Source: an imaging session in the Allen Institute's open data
# Inhibition in visual cortex before and after a mouse gives up its task

For 45 minutes a mouse watched flashing photographs and licked for water when the picture changed. Then, quite abruptly, she stopped answering and took to running. The pictures carried on as before, and so did a recording of 409 inhibitory neurons in her primary visual cortex.

Much of what those neurons did survived her loss of interest. They still signalled which picture was showing, and they still jumped when it changed. One thing weakened. Cells in the top 160 µm of cortex had responded well to repeated pictures only when she was running, and now that response fell by roughly a quarter to a third for comparable pictures and running. Deeper cells kept most of theirs. The upper cells also held the session's other surprise: when the pictures finally stopped, nearly a quarter of them became more active than they had been in the previous ten minutes.

## The circuit and the experiment

Cortical inhibitory neurons come in several families. Parvalbumin cells restrain the cell bodies of excitatory neurons, and somatostatin cells restrain their dendrites. VIP cells mostly inhibit other inhibitory cells. Layer 1, just under the surface, has its own inhibitory cells, which sit among axons from distant brain areas and can impose long-lasting inhibition on the tips of excitatory dendrites (Abs et al., 2018, Neuron). The mixture shifts with depth, with layer 1 and VIP cells common near the surface and parvalbumin and somatostatin cells more common below.

In this four-month-old female, inhibitory neurons of all families made the calcium indicator jGCaMP8s. The families cannot be told apart here, so any cell type named below is a guess. Eight planes, each 400 µm across, were imaged about 11 times a second. The 220 cells at 28–160 µm, in layer 1 and upper layer 2/3, are called upper cells here. The 189 at 202–314 µm are called deep cells. Activity is given as ΔF/F, the percentage change in a cell's fluorescence from its baseline. The focus drifted over the hour, changing the contrast of two-thirds of upper cells and a third of deep cells more than twofold.

The mouse was still in training on the Allen Institute's change-detection task. One of eight natural pictures appeared for a quarter of a second, followed by half a second of grey, over and over. A lick just after a change of picture earned water, and a premature lick postponed the change. She was impulsive, and cut short 84% of trials. A picture therefore typically repeated for 20 seconds, and once for 96.

She could nevertheless do the task. In the first 45 minutes she caught 84 of 95 changes (88%), licking after about 0.35 s, and licked at 28% of comparable repeats. When running briskly, she braked at the flashes even if she did not lick, from 17 to 7 cm/s on average. In the last 15 minutes she caught 7 of 44 changes (16%), and her mean speed tripled from 4 to 12 cm/s. The lick sensor fired about as often as before, but now mostly during fast running and without regard for the pictures, so many of those contacts may not have been licks. She had earned nearly 0.9 ml by then and may simply have had enough.

## 1. Upper cells need running to respond well to a repeated picture

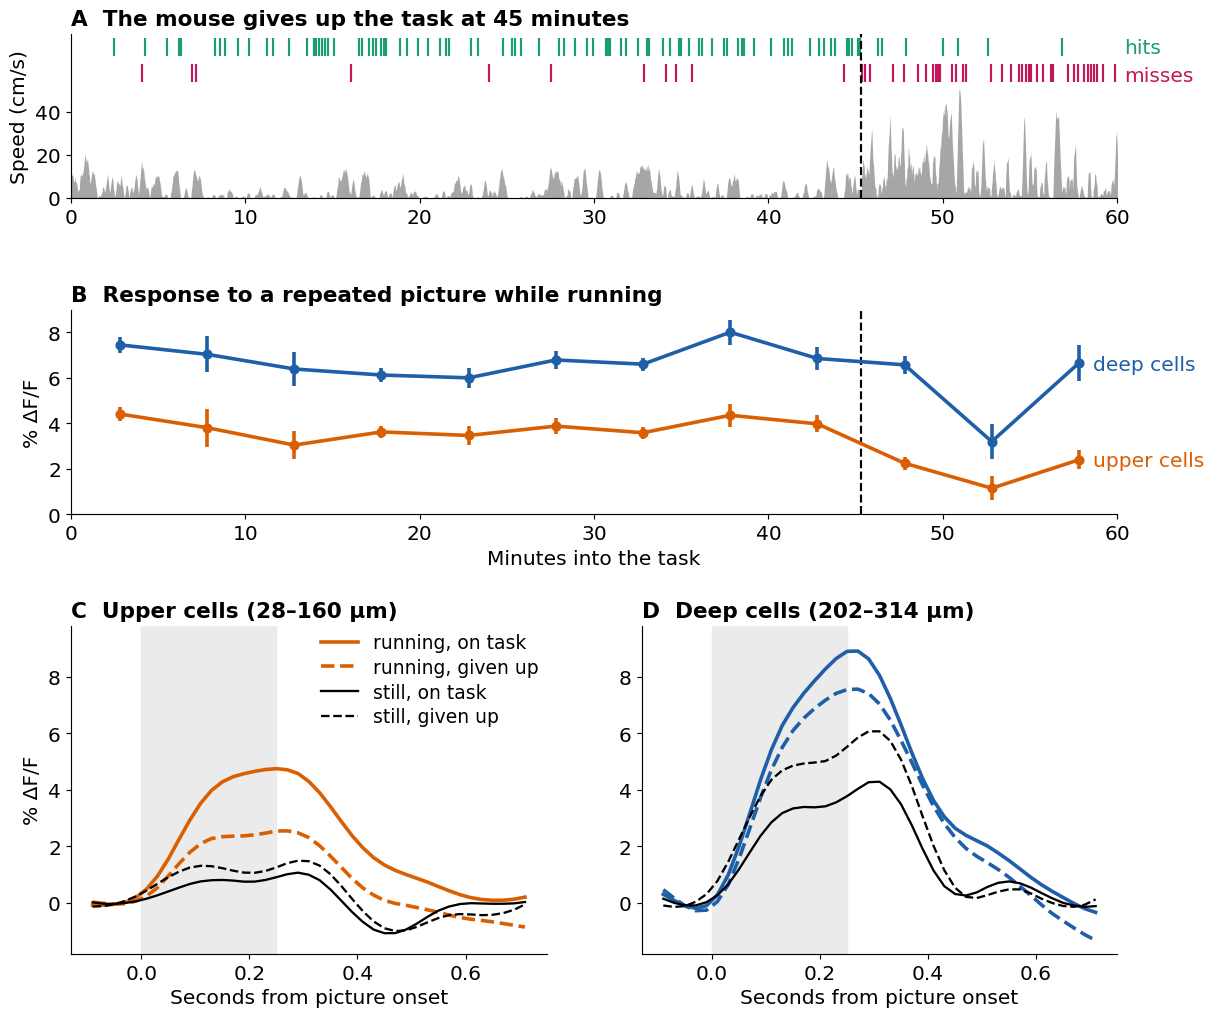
Running raised the activity of 92% of the cells, by a median of 16% ΔF/F across the population. Only four cells were reliably lowered by it. Such widespread recruitment is known: during visual stimulation, locomotion activates VIP, somatostatin and parvalbumin cells alike (Pakan et al., 2016, eLife).

Depth mattered for the brief response to each flash (panels C and D, where shading marks the picture). While the mouse was on task, deep cells rose by 3.2% ΔF/F per flash when she was still and by 6.8% when she ran. Upper cells rose by only 0.7% when she was still and by 3.9% when she ran. Running thus added a similar amount at both depths, but the upper cells started from almost nothing. In the still mouse, upper cells also dipped below their starting level about 0.45 s after each flash began.

Some of this signal belongs to the mesh of inhibitory axons and dendrites around each cell, which also lights up with every flash. With standard correction, 80% of cells were excited by the flashes. With the surrounding glow subtracted in full, a deliberately harsh test, 69% of deep cells and 35% of upper cells were. On that harsh measure, 20% of upper cells were suppressed by a flash in the still mouse and 10% excited. In the running mouse, 8% were suppressed and 40% excited. Subtracting too much can itself mimic suppression, and with standard correction only 7% were suppressed in the still mouse.

One possible explanation is that each flash delivers both excitation and inhibition to the upper cells, and the animal's state sets the balance. Deep cells, nearer the layer where visual input arrives, would get enough excitation in either state.

## 2. After she gives up, running adds less to the upper cells' response

When the mouse abandoned the task, the upper cells' flash response during running dropped from 3.9% to 2.1% ΔF/F. It had stayed between 3.0% and 4.4% in each of the nine preceding five-minute periods, and it was below that range in all three that followed (panel B). The decline appeared in all four upper planes and in 82% of upper cells. Deep cells went from 6.8% to 5.9%, and only 56% of them declined.

Part of this reflects what she saw and how she moved. She ran faster and braked less, and the least effective picture happened to make up 28% of the flashes during running, against 6% before. With picture, speed and braking allowed for, the upper cells lost 37% of their response (95% interval, 19–60%). The deep cells lost 9%, which is indistinguishable from no loss. Counting only sustained running, or allowing for a steady trend over the hour, left an upper loss of about 24%. The strictest allowance for her movements left 16%, within the noise. Drift is an unlikely cause, since cells that grew brighter and cells that grew dimmer both showed the drop. Subtracting the surrounding glow made it larger.

The cells had not become generally less responsive. In the still mouse, the deep response grew from 3.2% to 4.8% after she gave up, and the upper response stayed at about 1%. What shrank was the difference between running and standing still, reliably so only in the upper cells. The deep cells were not immune, however: their response during running halved for one five-minute period before recovering.

Running while watching for a reward may thus be a different cortical state from running for its own sake. Acetylcholine is one candidate for the difference, since an inhibitory cell's sensitivity to brain state goes with the acetylcholine receptors it expresses (Bugeon et al., 2022, Nature). Feedback into layer 1 is another. Both are guesses. The mouse gave up only once, so quitting cannot be separated from satiety or her new style of running, and her pupil size and gaze were not available.

## 3. Each picture sets a standing pattern across the population

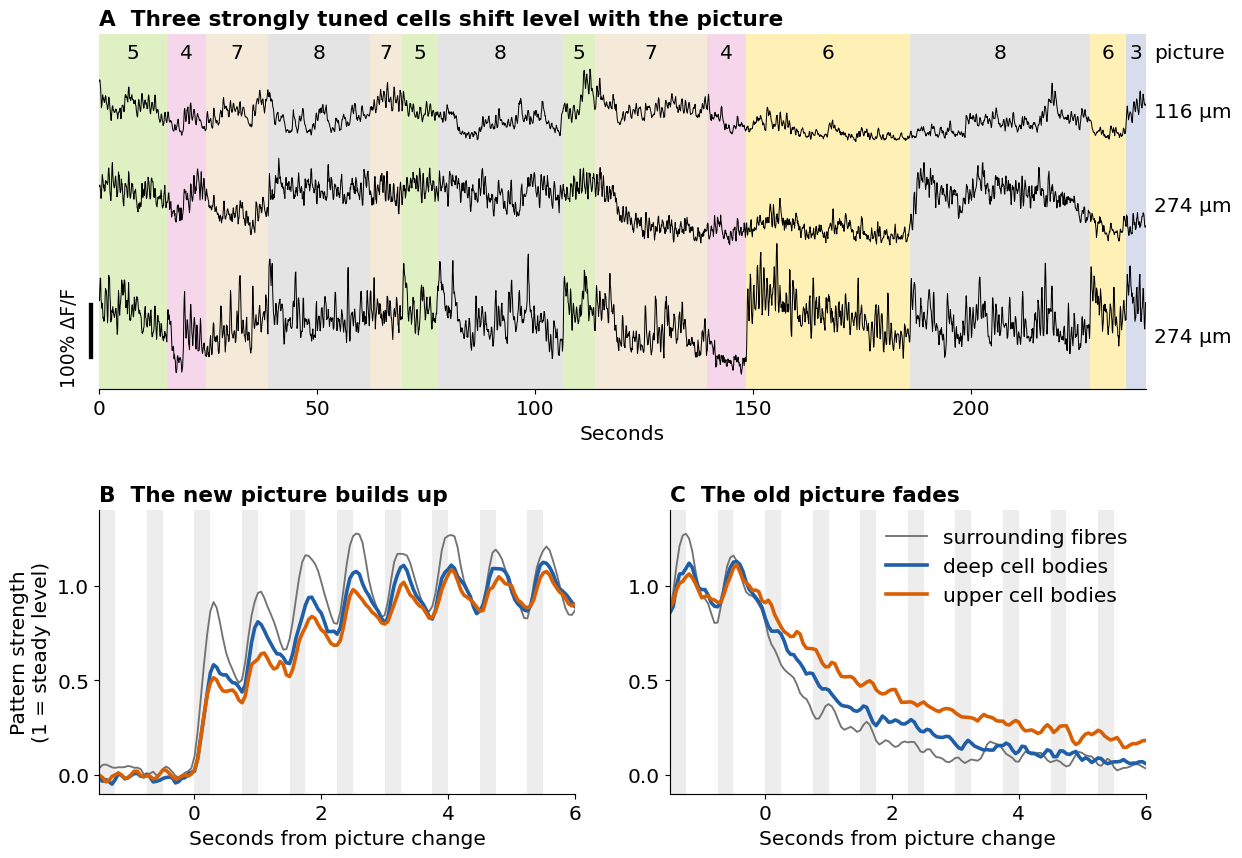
The flash response is a small ripple on something larger. As a picture repeated, a cell's average level shifted to a value particular to that picture, and the shift lasted through the grey gaps (panel A shows three strong examples). At the end of the gap, with nothing on the screen, the level depended on the picture in 93% of cells, after allowing for running, licking and drift. For the median cell, the best and worst pictures differed by 14% ΔF/F, against an average flash response of about 2.5%. Cells still wandered widely around these levels: the picture accounted for 8% of the median cell's variation, and running for 18%.

Together the cells were far more reliable. A single gap was enough to identify the picture from the population 99.8% of the time, on held-out stretches of the session, where chance is 12.5%. The 46 cells of the most superficial plane managed 71% alone. Patterns measured while the mouse was nearly still identified pictures while she ran (99%). Patterns from the first 45 minutes still worked after she gave up (98%, or 88% from upper cells alone). They did not wear out with repetition either, being as strong after 40–50 flashes as after 10–20.

Preferences were uneven, with two of the eight pictures the favourites of 52% of cells. But near neighbours were no more alike than cells over 200 µm apart: their preferences correlated at 0.15–0.2 in both cases. The tuning also survived full subtraction of the surrounding glow, so it belongs to individual cells.

Most inhibitory cells in this area are known to carry information about natural images (Bugeon et al., 2022). The shared bias here probably reflects which pictures put strong features in this patch of the visual field. The individual differences probably reflect which excitatory neurons each cell listens to.

## 4. The old picture lingers longest near the surface

After a change, the new pattern built up in steps, one per flash, while the old one faded (panels B and C). Deep cells reached about 90% of the new pattern by the fourth flash, and upper cells by the fifth. The old pattern fell to half strength 0.85 s after the change in deep cells and 1.45 s after it in upper cells. The times were similar when the mouse did not lick.

This looks like a memory of the previous picture, which is just what the task requires. The surrounding fibres argue otherwise. They belong to the same inhibitory population and also carried picture-specific patterns, but theirs halved in only 0.3 s at depth and 0.5 s above. If the cells had gone on firing for the old picture, their axons should have kept the pattern too.

The more probable mechanism is that calcium accumulates in cell bodies from flash to flash and clears slowly, more slowly in the upper cell types. The standing levels are then a running average of recent picture-selective firing. They do not show that the cells fire through the gap, though some persistent firing cannot be excluded.

## 5. The cells report changes that the mouse ignores

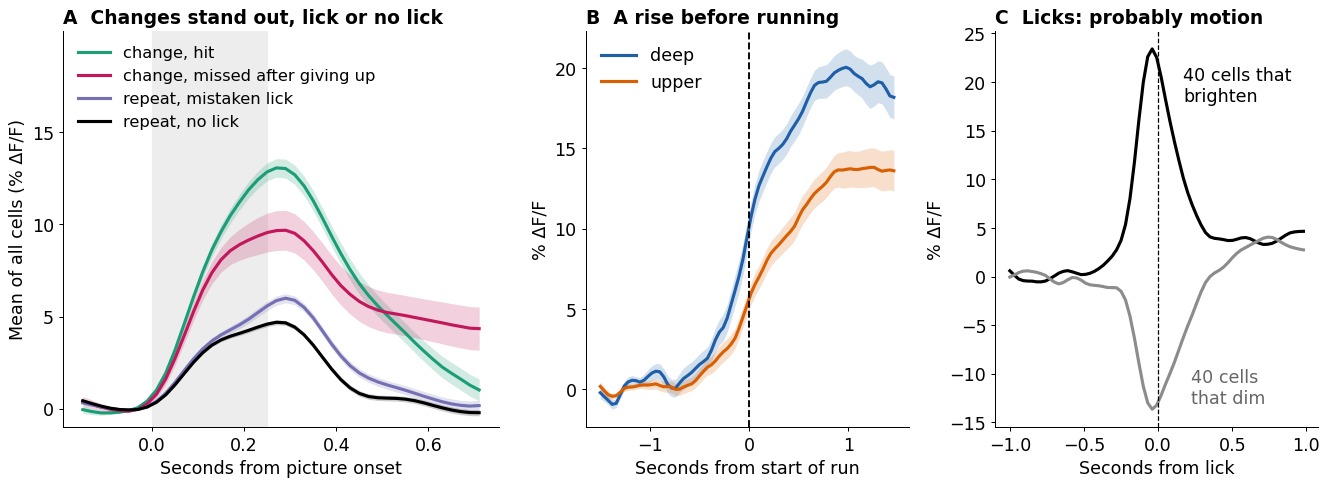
A new picture drove the population 2.6 times as hard as a repeat: 8.9% against 3.4% ΔF/F, measured 100–190 ms after onset and so ahead of the lick (panel A). The response was reliably larger in 69% of cells, or 42% under the harsh glow correction, and smaller in just one cell. The proportional boost was greater in upper cells (3.4-fold) than in deep cells (2.2-fold). Sham changes, in which the same picture came again, produced no boost.

The extra response was 6.4% ΔF/F on hits and 5.1% on the 37 changes missed after she gave up, a difference within the noise. The two responses separated more clearly later, as the mouse braked and licked. Her failure in the last quarter hour was therefore not for lack of a change signal in this circuit.

Her 11 misses while on task may be different. Their extra response averaged only 2.1%. But seven were changes to one particular picture, which she caught only 4 times in 11, and with pictures and speed allowed for the shortfall was marginal. She may simply have found that picture hard to notice, although the detailed pattern across cells still marked most of the misses as changes.

The likely source of the boost is adaptation. Pathways carrying the repeated picture weaken, and a new picture arrives through fresh ones. A model built on depressing synapses matches neural activity and mouse errors in this task better than one built on persistent activity (Hu et al., 2021, PLoS Computational Biology). Here the response to a repeat had settled by about the tenth flash, and longer runs of the old picture did not enlarge the response to the new one.

## 6. The cells slightly anticipate running, but hardly predict mistaken licks

If the mouse licked at repeats because her visual cortex occasionally mistook them for changes, those repeats should have evoked large responses. They did not. The early response was 3.9% ΔF/F on 308 repeats followed by a lick and 3.6% on 863 without one. Activity just before the flash was no better guide, scoring 0.53 on a scale where 0.5 is chance and 1 is perfect prediction. Her impulsive licks were therefore not driven by a false change signal in these cells.

Running was different (panel B). Across 48 starts from rest, the population had already risen by 2.8% ΔF/F in the period 0.4 to 0.15 s before the wheel got going, and 86% of cells moved upward. She often rocked the wheel slightly before setting off, however. Timed from its first half-millimetre of movement, the early rise was about 1.5%, a tenth of the eventual increase. This fits an arousal or motor signal that reaches visual cortex just ahead of locomotion, although small postural movements could contribute.

At the lick itself, 46% of cells brightened and 30% dimmed. This is probably not firing. The two groups traced near-perfect mirror images, each about 0.3 s wide, without the slow decay of a calcium signal (panel C). In the six shallowest planes, the cells that brightened with a lick also tended to brighten as the tissue drifted over the hour (correlations of 0.6–0.9). Licking seems to nudge the brain through the plane of focus. That link was weak in the two deepest planes, where real lick signals may be mixed in. The same movement hides any response to reward.

## 7. When the pictures stop, some upper cells surge

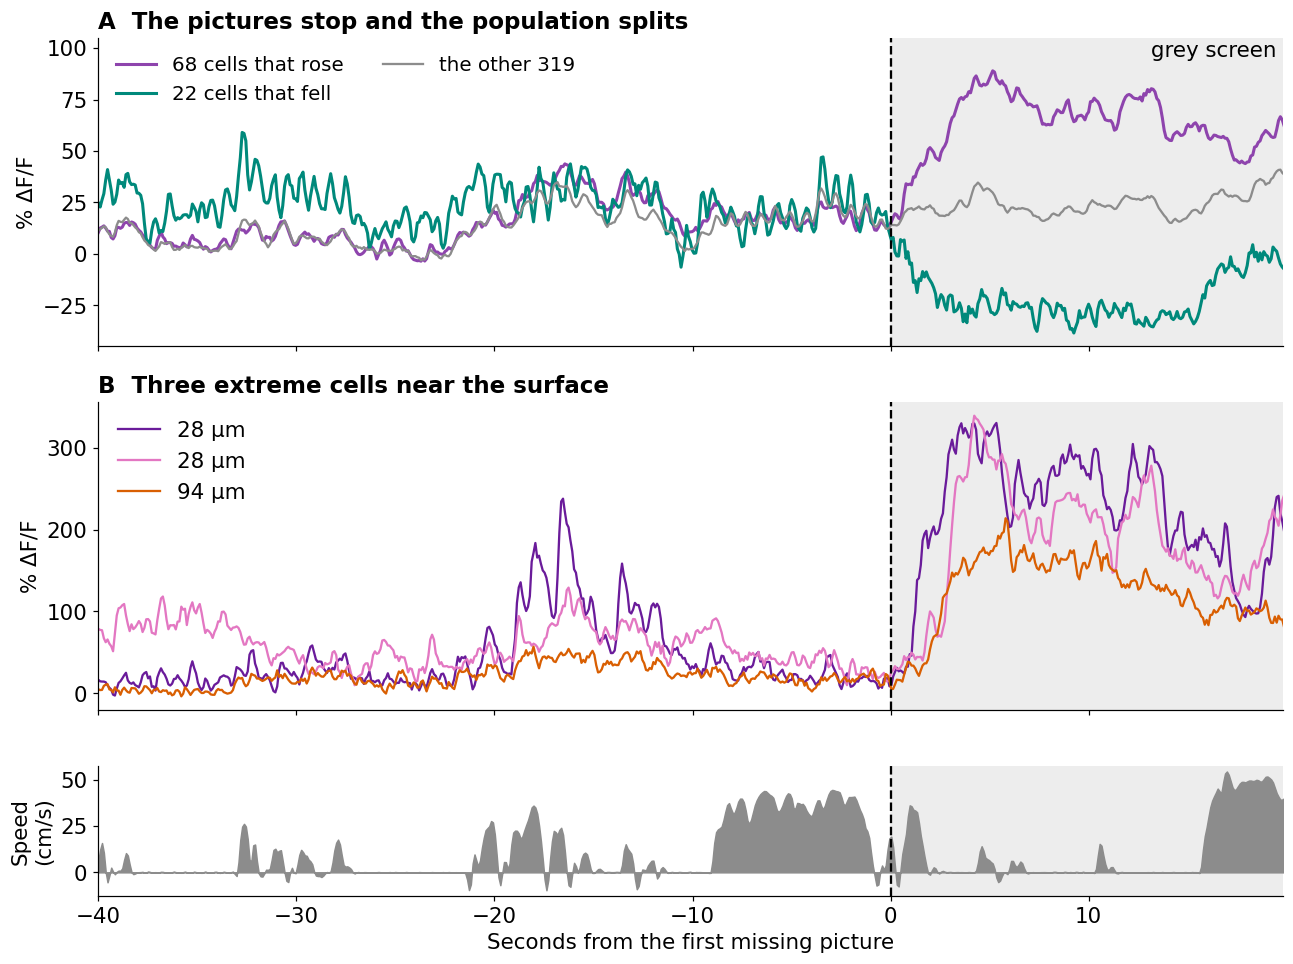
The session ended with 20 seconds of plain grey, and the mouse stood nearly still for most of it. Stillness normally quietened these cells. Instead, 68 of them became more active than in any equally long stretch of the previous ten minutes. Their mean level went from 18% to 70% ΔF/F, getting halfway to its peak about 3 s after the first missing picture. In other nearly still periods, no more than 23 cells set such a record, although a few bouts of running produced as many as 112.

The rising cells made up a third of the most superficial plane, 23% of all upper cells and 10% of deep cells. They had been weak responders to flashes, at a median of 1.1% ΔF/F. There had also been a hint of the surge in every cycle. A fifth of all cells crept upward towards the end of each grey gap, and these were almost three times as likely as the others to surge (35% against 12%). Another 22 cells, mostly deep, fell to record lows, not an unusual number for a still period. They had been among the strongest flash responders, at 9.3%.

VIP cells in well-trained mice are suppressed by familiar pictures, ramp up between them, and ramp further when one is omitted (Garrett et al., 2020, eLife). The rising cells resemble them, but many lay in layer 1, so other families probably take part. One guess is that flash-driven inhibitory cells hold them down, and that they escape when the flashes end. Surprise may add to this, because the same cells were not unusually active during the grey screen before the task, though she was running then and the focus differed. The ending happened only once, and these explanations cannot be separated.

Without pictures, the population kept much of its organisation. Pairs of cells that fluctuated together during the task also did so in the two brief grey periods. The two sets of pairings correlated at 0.49, against 0.67 for equally short samples of the task and under 0.03 by chance. They bore little relation to shared picture preference (0.08). Cell type and common state inputs probably decide who fluctuates with whom.

## The most unusual cells

The burstiest cells gathered in layer 1. The plane at 28 µm held 11% of the cells but nine of the ten most prone to rare, large bursts. It also drifted most, but the bias held within five-minute stretches. One cell there produced 36 bursts exceeding 120% ΔF/F. Only three came within two seconds of a picture change, as chance would predict, and their trigger is unknown. Another, which came into focus only as the session went on, averaged 259% ΔF/F during the final grey screen (panel B of the last figure), when its best comparable stretch in the preceding ten minutes had been 98%.

In this one mouse, then, inhibitory cells at every depth reported the picture and its changes, whether or not she used the information. The cells nearest the surface depended most on circumstance: whether she was running, whether the pictures kept coming and, less certainly, whether she was still working for water.

